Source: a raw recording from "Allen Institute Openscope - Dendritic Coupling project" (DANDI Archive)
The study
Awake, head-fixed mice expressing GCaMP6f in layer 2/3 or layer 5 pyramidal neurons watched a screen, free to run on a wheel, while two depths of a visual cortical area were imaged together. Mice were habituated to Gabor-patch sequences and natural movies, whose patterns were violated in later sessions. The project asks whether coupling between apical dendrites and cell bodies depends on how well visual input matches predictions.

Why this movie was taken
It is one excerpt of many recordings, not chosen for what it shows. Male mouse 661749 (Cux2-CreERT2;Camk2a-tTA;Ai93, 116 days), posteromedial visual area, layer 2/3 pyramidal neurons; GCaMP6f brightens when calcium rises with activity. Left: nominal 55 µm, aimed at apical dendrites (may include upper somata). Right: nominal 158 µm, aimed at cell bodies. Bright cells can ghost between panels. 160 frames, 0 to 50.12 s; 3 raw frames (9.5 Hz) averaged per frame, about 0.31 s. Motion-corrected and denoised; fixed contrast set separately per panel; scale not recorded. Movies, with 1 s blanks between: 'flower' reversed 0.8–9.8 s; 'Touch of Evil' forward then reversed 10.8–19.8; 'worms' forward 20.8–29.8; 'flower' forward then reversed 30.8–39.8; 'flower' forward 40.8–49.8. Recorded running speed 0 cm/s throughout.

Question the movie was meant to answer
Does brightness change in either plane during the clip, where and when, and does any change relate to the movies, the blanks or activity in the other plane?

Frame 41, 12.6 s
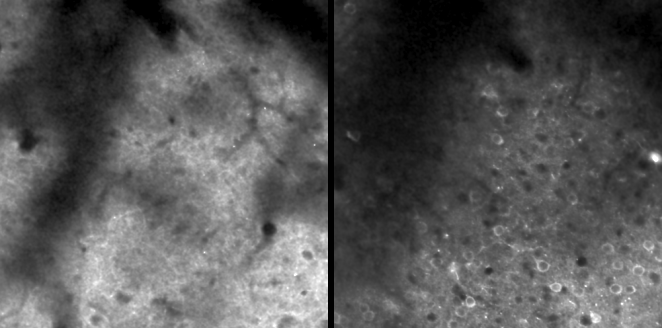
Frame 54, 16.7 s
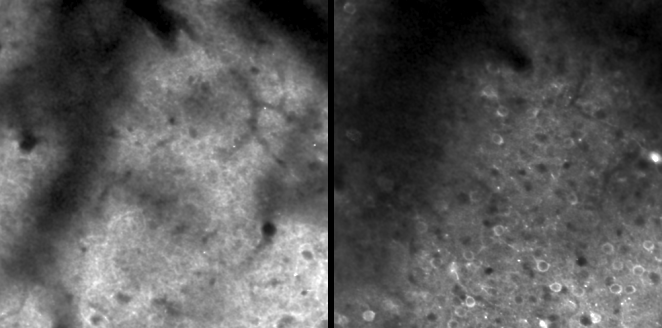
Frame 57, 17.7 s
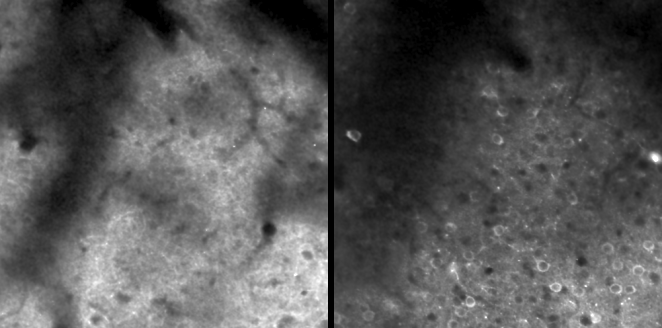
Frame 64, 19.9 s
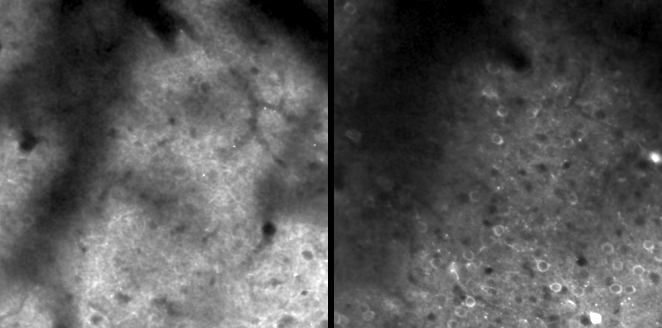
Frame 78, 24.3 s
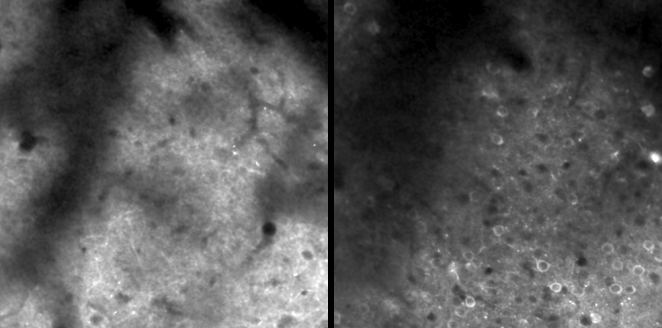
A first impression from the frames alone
A shallow neurite fires at the end of every single-direction clip and at neither end of the mixed clips. Seen: it brightens at 9.5-9.8, 29.6-29.9 and 49.5-49.8 s, starting just before or at clip end, and no comparable rise was noted at 19.8 or 39.8 s. The three clips that trigger it play in one direction throughout (reversed 'flower', forward 'worms', forward 'flower'). The two that do not are the forward-then-reversed clips. Their last images differ, so one simple image feature is an awkward explanation. Inference: an ending anticipated from an unbroken sequence could drive this process, and a mid-clip reversal could abolish it. In this excerpt clip type alternates perfectly, so a 20 s rhythm or chance fits equally well.

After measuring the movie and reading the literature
Neurite flashes near three of five clip ends
In one mouse watching short films, one thin nerve process lit up strongly only three times in 50 seconds, each time within about 0.7 seconds of one of the five clip endings, but five endings are too few to tell whether it cares about how the clip was played.

Dependence on playback direction could not be tested: it needs many clip ends of each type, and this excerpt has five, with clip type alternating perfectly.

What is seen is clear. A short oblique process at the edge of the shallow plane brightens strongly three times, at frames 31, 96 and 159 (9.45, 29.94 and 49.79 s; z about 12, at least 27-30% above baseline), near three of five clip ends. One small mid-clip rise occurs at 4.1 s. There is nothing at 19.8 s. At 39.8 s a faint diffuse rise, about a tenth of an event, beats every local control but lacks the process's shape. Motion, crosstalk and repeated frames do not explain the events. Averaging three raw frames and denoising can blur their onset by a fraction of a second but not create them (inference).

An association with clip ends is likely. In a scan of all phases of the 10 s cycle, repeatedly locked sites, three at clip end, appear only at the end and half a second after it. Yet field-wide event counts do not rise consistently at ends.

The selectivity is much weaker. A deep-panel site peaks after four of five ends, including the mixed 'flower' clip, and in the opening blank, and misses only 'Touch of Evil'. Of five distinct sites active at two or more ends, three respond at a mixed end. So end-related activity here need not be abolished by reversal and can fail on individual clips. In the reader's favour, the true labelling is the best of the ten possible under a relative threshold (three distinct sites), falling to two sites when the deep site's smaller peak is counted. The rule was also chosen after seeing the data.

Timing resists the simplest offset account in one event of three: the first is full before the nominal end. Its lead over the deep site is clear there, small at the second, and depends on threshold at the third. Late-clip content, eye movement, anticipation or a 20 s rhythm remain possible; final images and eye position are not in the record.

Four days later, at a slightly different depth and with the mouse running, the mapped position is silent at five ends, perhaps because the process is out of plane. Other mice offer no equivalent cell.

The nearest known result that I opened is the predecessor dataset's mean transients at stimulus offset (PMC10192216); work in PM attributes pre-stimulus ramping to elapsed time, not prediction (PMC13496207). What is left is one process with three end-associated events. A sparse, variable transition response is my inference, at about 65%.

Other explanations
1. Anticipation of the clip end, abolished by mid-clip reversal (reader). For: 3/3 versus 0/2; event 1 precedes the end; best of ten labellings. Against: 1-in-10 pattern after the fact; clip type alternates perfectly; 0.4-0.5 s onset jitter; 3 of 5 end-active sites respond at a mixed end; possible weak rise at 39.8 s. About 7%. Needed: full-session sorting by type and title; not available.
2. 20 s rhythm. For: intervals 20.5 and 19.8 s; nothing in frames 1-3. Against: two intervals only. Not excluded. About 8%.
3. Late-clip image content. For: onset before the end in event 1. Against: three different endings would have to be effective. Final images are not in the record. Within the best explanation.
4. Eye movement, pupil or arousal at clip ends. For: stationary mouse can still move its eyes; saccade-responsive cells reported (PMC10506534, abstract only). Against: no global brightness step. No eye data. About 10%.
5. Chance clustering. Three uniform events all within 0.6 s of any of five ends: p about 0.0017 (my calculation), about 0.03 expected among 16 sites, assuming independence. A whole-cycle circular-shift test gave only 4%, but shifts of about 10 s realign with ends. About 7%.
6. Motion, edge, crosstalk or repeated-frame artefact: tested, not supported. About 3%. Three-frame averaging (0.31 s) and temporal denoising can blur onset order, so sub-frame leads are not secure; they cannot create three isolated, neurite-shaped events (inference).

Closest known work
Nearest: PMC10192216 (opened, passages): predecessor OpenScope dataset, pyramidal somata and apical dendrites, ROI-averaged transients at stimulus offset. Same: offset-aligned activity. Differs: Gabors/flow, dandiset 000037, averages. What is left as new: one process in PM, films, 3 of 5 ends, one event preceding the end; an example, not a principle.
PMC13496207 (opened, passages): medial visual cortex PM and parietal cortex, passive mice; ramping before predictable stimuli reflects elapsed time rather than prediction. Differs: brief audiovisual stimuli, no films.
PMC10849505 (opened, passages): V1 L2/3, learned sequences; raised activity when an element is omitted, little response to wrong order. Differs: V1, omission not clip end.
PMC8397750 (opened, one passage; abstract): V1 natural-movie responses are sparse episodes with gain unstable over weeks; no offset result found with my terms.
PMC10860604 (opened, passages): pattern-violation responses, no film result found.
PMC12094227 and PMC10506534: abstracts only.

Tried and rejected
My earlier claim that the neurite leads the deep offset site in all three events is withdrawn. By 50%-of-peak it leads by 0.64, 0.17 and 0.26 s, but by fixed thresholds it does not at 49.8 s (neurite -0.39/-0.27, deep site -0.55/-0.27 s), where the excerpt also ends before the deep site stops rising. The lead is clear in event 1, about one frame or less in event 2, unresolved in event 3.
Phase-normalised registration returned zeros, replaced in a check. A first script crashed on an unsupported argument. Circular-shift test replaced by a phase scan. Field-wide event counts at ends are not consistently raised (L 5, 1, 9, 4, 2 against mean 2.6; R 5, 5, 12, 4, 2 against 4.1), so no population-wide end response. The 39.8 s bump is unresolved rather than dismissed.

